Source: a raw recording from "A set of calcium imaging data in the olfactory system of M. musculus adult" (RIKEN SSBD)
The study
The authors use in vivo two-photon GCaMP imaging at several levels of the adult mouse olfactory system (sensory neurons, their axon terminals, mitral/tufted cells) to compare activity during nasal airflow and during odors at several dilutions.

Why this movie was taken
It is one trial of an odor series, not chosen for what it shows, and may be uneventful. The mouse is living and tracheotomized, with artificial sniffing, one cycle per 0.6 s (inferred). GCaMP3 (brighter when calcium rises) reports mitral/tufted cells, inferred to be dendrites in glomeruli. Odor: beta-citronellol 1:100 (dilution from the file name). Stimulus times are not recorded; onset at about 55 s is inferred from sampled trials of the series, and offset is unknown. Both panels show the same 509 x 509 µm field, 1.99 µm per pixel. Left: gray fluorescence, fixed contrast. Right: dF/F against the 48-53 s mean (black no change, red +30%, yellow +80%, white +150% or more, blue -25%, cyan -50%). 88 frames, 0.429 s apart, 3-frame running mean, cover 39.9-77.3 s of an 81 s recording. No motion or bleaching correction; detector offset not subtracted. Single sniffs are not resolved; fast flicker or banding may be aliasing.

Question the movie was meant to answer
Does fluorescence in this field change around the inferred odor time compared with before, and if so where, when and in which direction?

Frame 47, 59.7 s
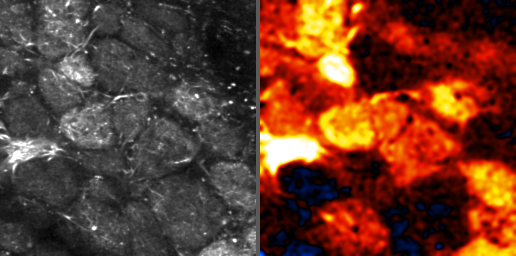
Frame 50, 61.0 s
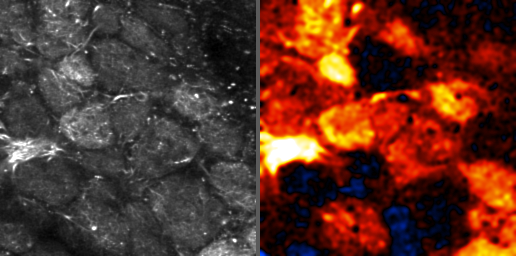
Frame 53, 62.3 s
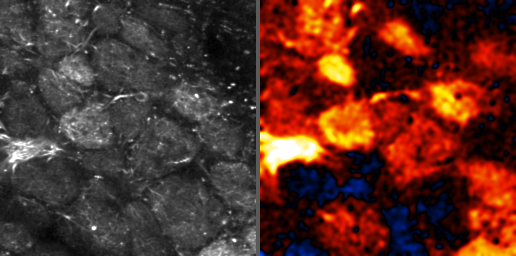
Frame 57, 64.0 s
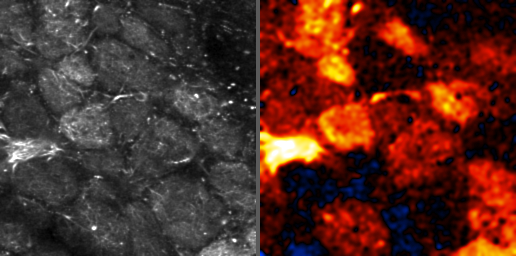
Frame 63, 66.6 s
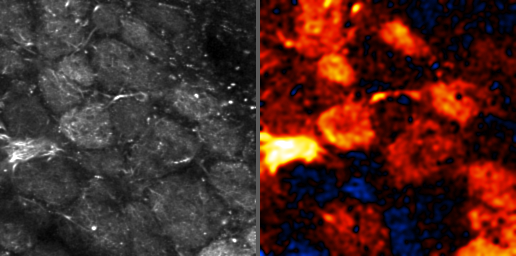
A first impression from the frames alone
Late, ramping tuft excitation that outlasts the odor response elsewhere. Seen: this territory is quiet when its neighbours jump at 55.4-56.2 s, begins rising near 57.5 s, reaches about +50% near 62 s, then stays high as most glomeruli collapse at 67.4-68.7 s and fades only by about 75.6 s. The rise has sharp borders. The earlier notes say a second trial repeats it. Known: GCaMP3 kinetics alone do not give a ramp of several seconds beside glomeruli that step within a frame or two, and slow, facilitating glutamate input to some glomeruli is known in mice (PMC8059884). Inference: slow odor access or clearance at its receptors, an odor metabolite or impurity acting as ligand, facilitating input, or slow recurrent excitation within the glomerulus.

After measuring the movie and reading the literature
One glomerulus answers the odor late and lingers
In a mouse smelling beta-citronellol, one of the 25 patches of brain-cell dendrites measured reached half of its response about four seconds after the others and stayed active about three to four seconds longer, in both trials that could be checked; the cause is untested.

The cause of this event was not tested: no axon-terminal recording, glutamate signal, odor sensor, dilution series or pharmacology was available. What can be tested is whether it happens, and it does.

When odor reaches this mouse, most responding glomeruli jump within about a second, adapt, and fall together near 67-69 s. From these edges I infer a pulse of about 12 s. Of 25 outlined territories, 18 responded in this movie and 17 in the repeat. One, the same in both, behaves differently. It reaches half-maximum at 59.5 and 60.2 s, against 55.3-56.0 s for all other responders, and falls to half at 71.6 and 71.2 s, against 67.1-68.9 s. It holds about +60-80% while the others adapt. A small bright glomerulus is mildly late in turning off, so lingering may be graded.

Imaging does not explain it. Drift is at most 0.35 pixel, sharpness of static puncta changes by about 1%, the target is unsaturated, and a mask from one trial recovers the course in the other. The running mean blurs edges by about half a second, far less than the lag, and the excerpt includes baseline and recovery. Subtracting surrounding light keeps the late rise and the tail.

The mechanism is less clear than I first wrote. Late, facilitating input fits, at about 50%. Slow glutamate rises and slow returns are known in particular glomeruli, with matching calcium (PMC8059884), and slow diversity survives multisynaptic block (PMC8578712). Several measurements go against a simple version. After ring subtraction the target dips by 5-13% just after onset in both trials, so early inhibition and release is a serious rival, at about 30%. In the repeat the signal begins falling with the neighbours (80% level at 67.2 s), so an equal delay at both edges is not established; two slow stages fit about as well as a dead time. The plateau humps differ between trials, and one maximum follows the common offset, as a partial rebound would. Slow odor access or a metabolite remains possible.

The nearest paper I opened, PMC4219419, describes mitral cells that rise and decay slowly during 15-s odors, most mitral and interneuron responses peaking after 3 s. What remains new is modest: a whole tuft territory doing this beside step-like neighbours, in one glomerulus, one odor, one dilution and two trials, probably from one animal. It is a clear, repeatable case of a known kind. The source paper could not be read; its Figure S4A-S4B, named in the file, may already show it.

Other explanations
Shares overlap where mechanisms combine.

1. Early suppression then release as neighbours adapt, or recurrent/tufted-cell excitation. About 30%, raised. For: possible early dip after ring subtraction in 2 of 2 trials; rise while neighbours fall; irregular plateau; rise at common offset in the main movie. Against: without subtraction there is no dip (-0.00 to 0.04); a tail of several seconds needs a further slow process.

2. Slow odor arrival and clearance at this receptor's epithelial zone. About 25%; would act through the favoured input. For: late rise and late fall. Against: 17 and 16 other responders show no such lag; irregular humps; early 80% fall in the repeat.

3. Metabolite or impurity as the ligand. About 10%. No chemistry available.

4. Pure OFF response. Under 5%: the rise begins about 10 s before the common fall. A rebound component is not excluded.

5. Artefact. Under 3%. Lateral drift at most 0.35 px; sharpness of static puncta changes by about 1%, so no focus shift; target unsaturated. The running mean spans about 1.3 s and can move an edge by about half a second, not make a half-rise about 4 s late or a tail. Excerpting cannot produce it: baseline, rise and return are all included. An assumed 0.6 s indicator deconvolution leaves a ramp and tail. Sniff aliasing would not make a single 10-s ramp.

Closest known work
Nearest: PMC4219419 (opened). Mouse mitral cells during 15-s odors: some rise and decay slowly or increase throughout; only about 25% of mitral and interneuron responses peak within 3 s; mitral onsets are usually 0.5-2 s or later. Same: long odor, slow rise and decay. Differs: individual cells, not a whole glomerular tuft territory; tufted cells there are fast.

PMC8059884 (opened): glomerulus-specific slow facilitating glutamate rises and slow returns after offset, repeatable, with matching calcium. Differs: 2-4 s odors in anesthetized recordings.

PMC8578712 (opened at passages): temporally distinct slow patterns persist after multisynaptic block. Differs: other odors, mechanism study.

PMC6597857 (opened at passages): mitral excitation outlasting sensory input after one inhalation; much shorter scale.

PMC13066794 (opened at passages): persistent post-odor glomerular activity in awake mice after 5-s odors, by nearly separate ON and OFF ensembles; this glomerulus is active in both periods.

PMC3610170, PMC9352350 (opened at passages): no match in the passages returned. PMC6826284 (abstract only): background on nasal sorption.

Left as new: one documented glomerular territory, silent or suppressed for about 2 s and lingering 3-4 s, beside step-like neighbours, with this odor.

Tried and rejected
- Lateral drift: at most 0.35 px in both movies.
- Focus shift: sharpness of static puncta 14.65-14.87 and 14.72-14.89 throughout.
- Mask circularity: a mask from one movie applied to the other gives the same course.
- Saturation: none in the target.
- Duplicate trial: frames differ by 9-10 grey levels on average.
- Bleed from neighbours: ring subtraction at 50% and 80% keeps the late rise and tail, but reveals a possible early dip, reported above.
- One-stage slow kinetics without delay: worst fit, with 10-12 s rise constants.
- My earlier statement that there was no early dip was too strong and is withdrawn; so is the claim that the lag is equal at both edges.
- Failed calls: part of a check (library argument; rerun as), a check (wrong folder name), checks (search limit).

